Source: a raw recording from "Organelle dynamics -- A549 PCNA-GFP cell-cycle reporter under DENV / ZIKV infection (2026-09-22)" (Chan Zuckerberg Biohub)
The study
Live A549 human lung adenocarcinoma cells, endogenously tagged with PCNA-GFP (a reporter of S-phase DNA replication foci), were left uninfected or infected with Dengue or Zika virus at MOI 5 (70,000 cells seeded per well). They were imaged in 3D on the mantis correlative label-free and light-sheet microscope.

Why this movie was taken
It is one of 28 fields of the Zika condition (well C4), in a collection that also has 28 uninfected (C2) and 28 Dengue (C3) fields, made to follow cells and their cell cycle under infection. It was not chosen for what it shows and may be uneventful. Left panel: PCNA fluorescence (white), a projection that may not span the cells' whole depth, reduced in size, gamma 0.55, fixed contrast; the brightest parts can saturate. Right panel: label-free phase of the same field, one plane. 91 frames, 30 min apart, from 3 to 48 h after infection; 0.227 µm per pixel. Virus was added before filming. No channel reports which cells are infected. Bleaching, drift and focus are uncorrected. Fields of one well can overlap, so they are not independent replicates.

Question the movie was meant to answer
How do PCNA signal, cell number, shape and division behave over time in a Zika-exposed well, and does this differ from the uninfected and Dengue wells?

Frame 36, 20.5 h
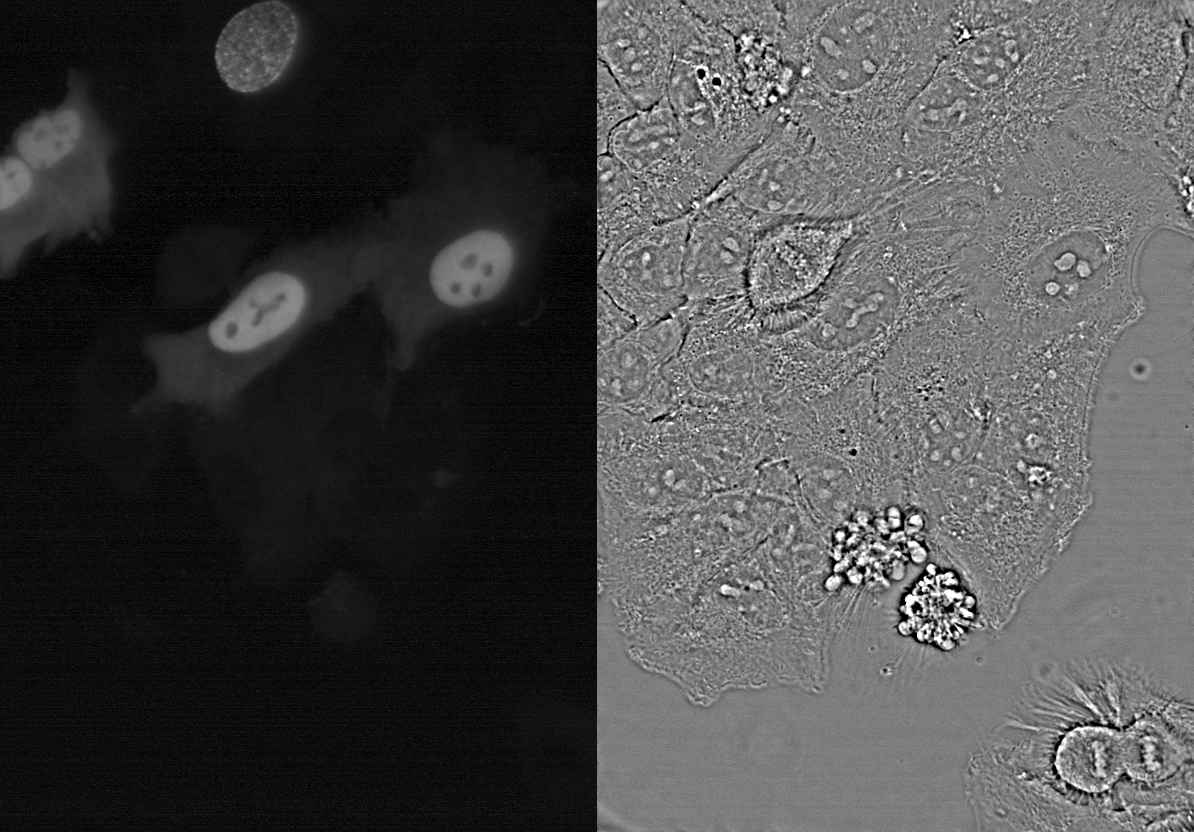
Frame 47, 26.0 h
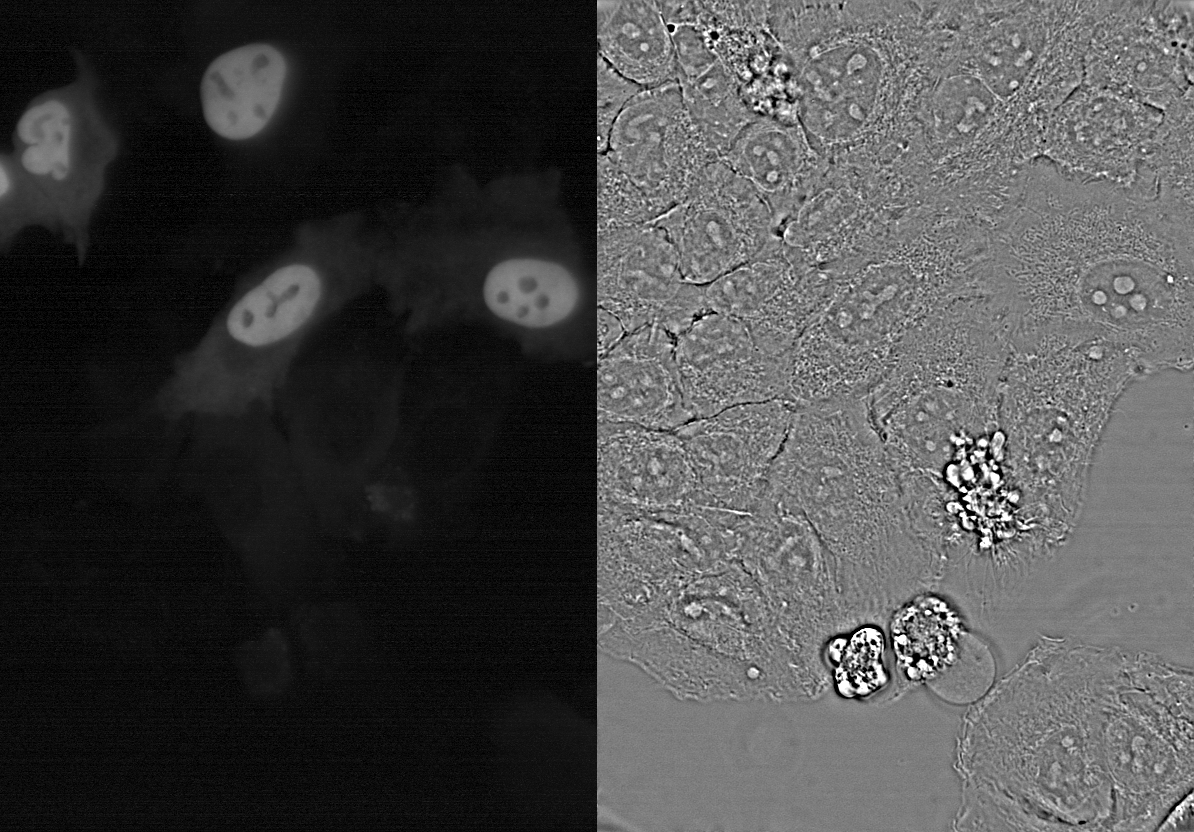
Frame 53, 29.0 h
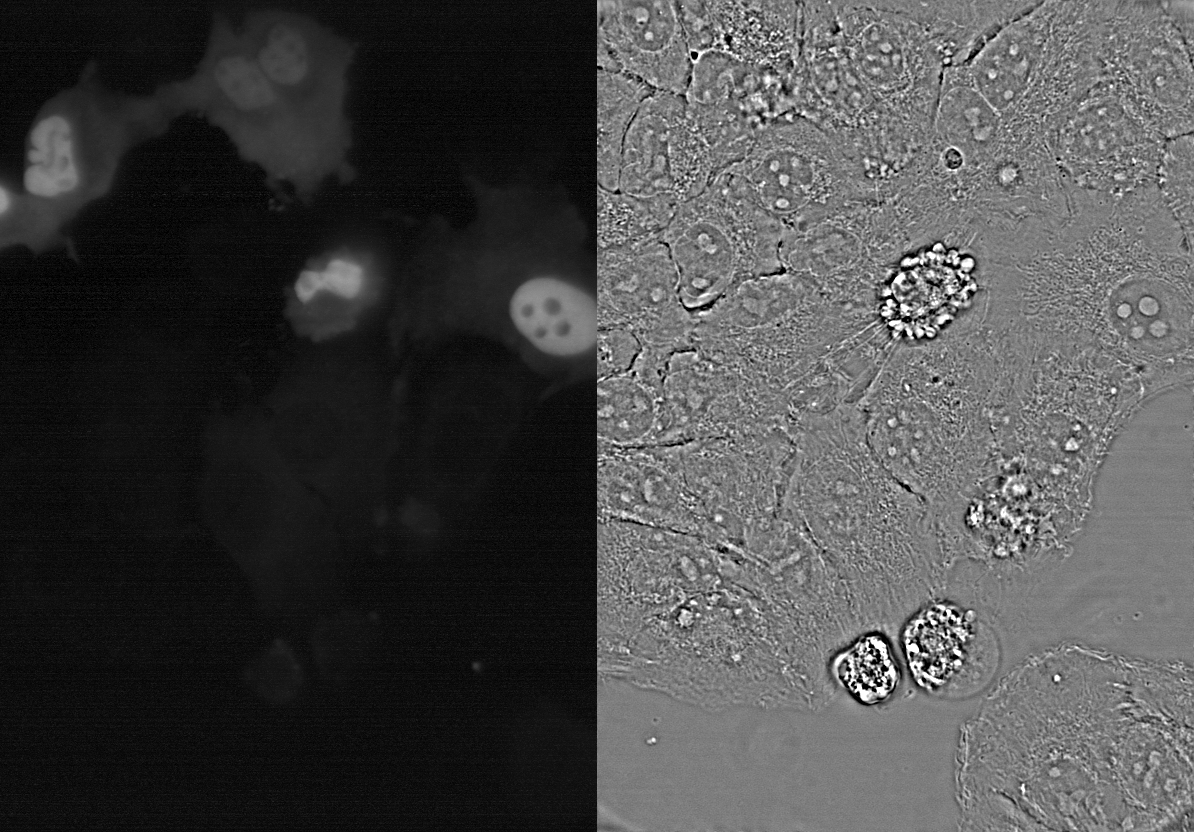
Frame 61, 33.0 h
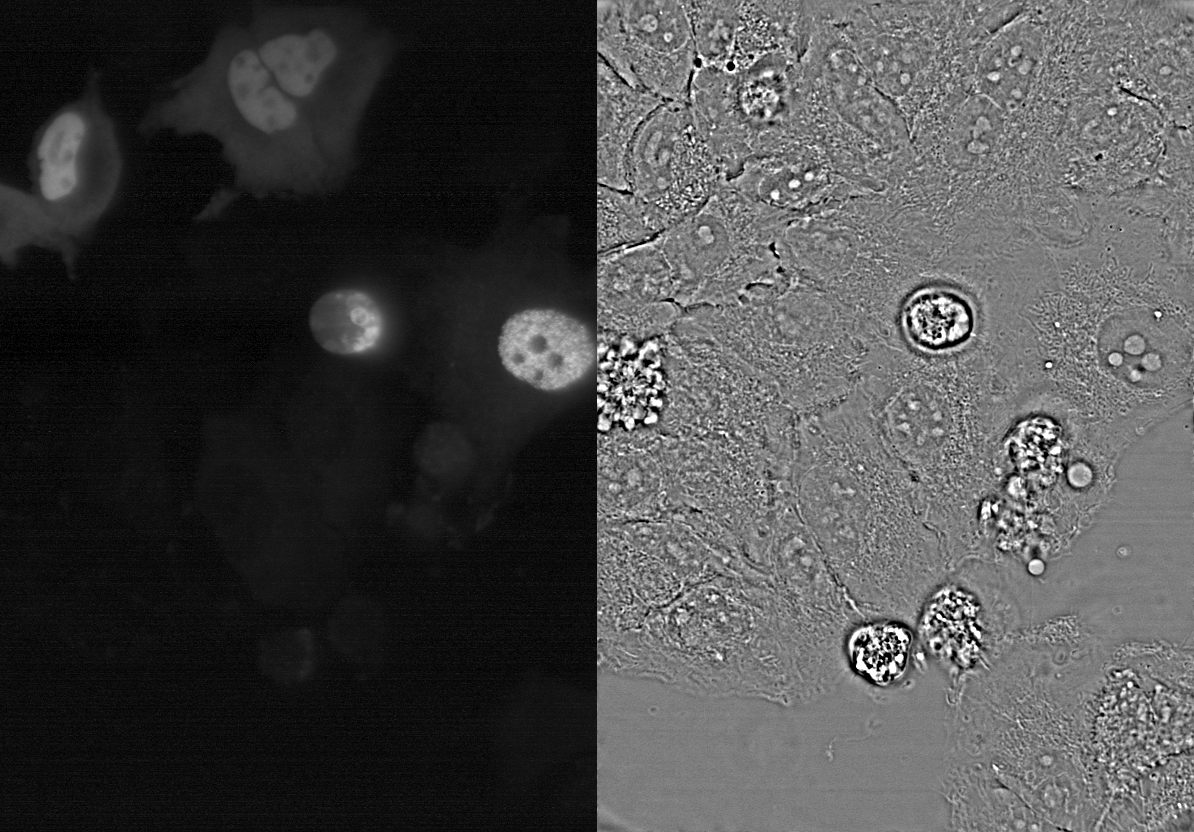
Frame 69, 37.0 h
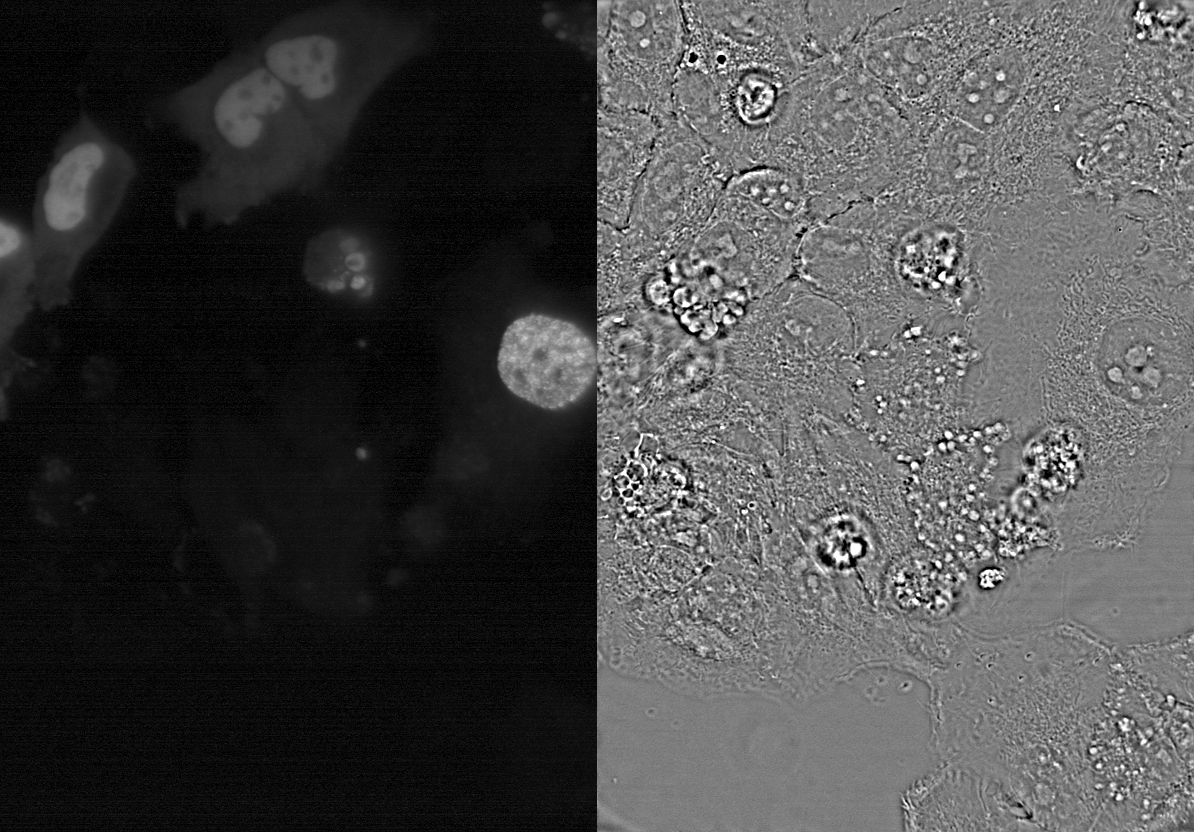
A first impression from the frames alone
Daughter cells keep unusually high cytoplasmic PCNA long after nuclear reimport should be complete. Seen: before dividing, both mothers had bright nuclei and almost invisible cytoplasm. After division, the cytoplasm stays clearly visible to 48 h, about 19 h after the upper division and about 31 h after the first. At 39 to 48 h the upper daughters have brighter cytoplasm but dimmer nuclei than the right central cell, so nuclear-to-cytoplasmic contrast is lower. Established: PCNA is normally reimported soon after the nuclear envelope reforms, and flavivirus proteases have been reported to damage nuclear pore components. Inference: daughters may have lasting weak import, a leaky envelope or normal G1 redistribution. Greater cytoplasmic thickness in less spread cells and the 0.55 gamma exaggerate dim cytoplasm. The left central cell, which stayed smooth without S phase for 25 h, held a brighter nucleus over fainter cytoplasm, so G1 alone may not explain it.

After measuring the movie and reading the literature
Daughters' cytoplasmic PCNA fits a long pre-S wait
Three of three measurable cells born in this Zika-exposed field kept some PCNA outside the nucleus for 20-31 hours without starting DNA replication, but newborn uninfected cells also keep it there before replicating, so a leaky nucleus is not shown.

What could not be tested comes first: there is no raw 3D volume, no import reporter and no infection marker, and cell thickness was not matched. The projection itself can make thick, poorly spread cells look brighter, and the nearby nuclei add glare. Cause is therefore untested.

After mitosis, PCNA that filled the cell must return to the daughter nuclei. In 3 of 3 measurable Zika-field daughters (2 divisions) the cytoplasm stays visible to 48 h: 45 and 42 units at 20 h in the upper pair, 45 at 31 h in the upper-left daughter. Nuclei nevertheless gain over cytoplasm: the ratio rises from 1.4-1.7 to 4.2, 3.2 and 5.6. In the upper pair most of this comes in the first 8-10 h, and one sister then stays nearly flat.

The comparison that made it look abnormal mixes cycle stages. The upper-right mother also had visible cytoplasm before S (about 22-39), and darkened to about 6 in S. The daughters showed no replication foci.

Visible cytoplasm in daughters occurs in 5 of 5 other movies, 3 of them uninfected. At 8.5-9.5 h uninfected ratios span 2.3-6.1 and Zika 3.1-3.9. One uninfected daughter in 0099 had no foci for 29.5 h while its cytoplasm more than doubled, 43 to 111 by 22.5 h.

Evidence against my reading: by 15-20 h, 3 of 4 uninfected smooth daughters lie above 4, while Zika daughters have 3.2-4.4 and two Dengue daughters 2.4-3.0. The overlap then rests on one uninfected cell. Cytoplasm also did not dim in S in every cell, so S entry is not a complete explanation. Some ring values disagree between placements.

A by-eye tally suggests the more interesting difference may be cycle progress: foci in 9 of 10 followed uninfected daughters, 0 of 3 here, 2 of 3 in Zika 0085 and about 2 of 8 in Dengue 0090. It was made after the fact, on related cells, in unreplicated wells, and supports no conclusion about infection.

The nearest opened paper, PMC5464964, already describes cytoplasmic release at mitosis and lower nuclear PCNA in G1; PMC11311332 reports the gradual rise in G1. Nucleoporin damage is published (PMC7354628), but nothing here tests it. The record has no paper.

Conclusion: the cytoplasm is visible as described in three cells, most likely an ordinary pre-S distribution held for a long time. An import defect is neither shown nor fully excluded.

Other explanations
1. Lasting import weakness or leaky envelope from infection: about 12% as a contributor. For: the low lean above; published nucleoporin damage. Against: N/C rises in 3 of 3 Zika daughters; the undivided Zika neighbour that entered S reached N/C 15-17 (5-14 with the other ring); one uninfected cell is as low. No infection marker.
2. Infection prolongs the pre-S wait and visible cytoplasm follows: about 50%, compatible with the main explanation. Post hoc tally by eye from sampled frames: foci appeared in 9 of 10 followed uninfected daughters (5 divisions; 0028, 0099, 0178), in 0 of 3 main-Zika daughters (2 divisions), 2 of 3 in Zika 0085 and about 2 of 8 in Dengue 0090 (4 divisions). Sisters are not independent, fields were not blinded, one field per infected well or two, observation windows differ, wells are unreplicated.
3. Cell thickness and spreading in a projection: about 50% as a contributor.
4. Gamma exaggerates the look but the signal survives linearising. Nuclear glare and neighbours contaminate the ring by an unmeasured amount.
5. Expression differs several-fold between cells, so comparing absolute brightness with the right central cell is invalid.

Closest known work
Nearest opened: PMC5464964 (passages): endogenously tagged PCNA moves to the cytoplasm at nuclear envelope breakdown, nuclear level is lower in G1, uniform in G1/G2, granular in S. Same reporter type; no infection, and no post-mitotic N/C in the passages read.
PMC11311332 (opened, passages): mean PCNA intensity rises gradually from the start of G1 in HeLa; no infection.
PMC7354628 (opened, passages): Zika and Dengue protease alters nucleoporins; nuclear envelope changes in Huh-7 at 24 h; no PCNA result in passages returned.
PMC10754076 (opened, passages): perinuclear Zika replication compartments; relevant only to the dark zone beside the indented upper-left daughter nucleus.
PMC4845342 (not opened, abstract opening): mentions Zika dysregulating the cell cycle in neural progenitors.
PMC9287670 (not opened): Zika displaces FOXG1 from the nucleus.
Left as new: only the untested possibility that daughters born under infection wait longer before S, with lower N/C.

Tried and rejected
Automatic segmentation outlined cytoplasm as nuclei in new daughters; dropped. Unguided tracking merged or swapped adjacent sisters in 0028, so daughters were remeasured at hand-placed positions; mother, undivided-cell and S-phase values still come from unguided tracks. The 0028 upper-right daughter's ring is contaminated around 7.5-11.5 h (N/C 1.8-2.3, then 5.6). Upper-right mother at frames 46-49 (N/C 2.4-4.0 in a check but 14-15) and right central late values (5-14 against 15-17) disagree between ring placements; only the coarse pre-S/S contrast is used. S entry was judged by eye. Binucleation of the upper pair was considered; a boundary appears by frames 62-64, so they are treated as two cells.

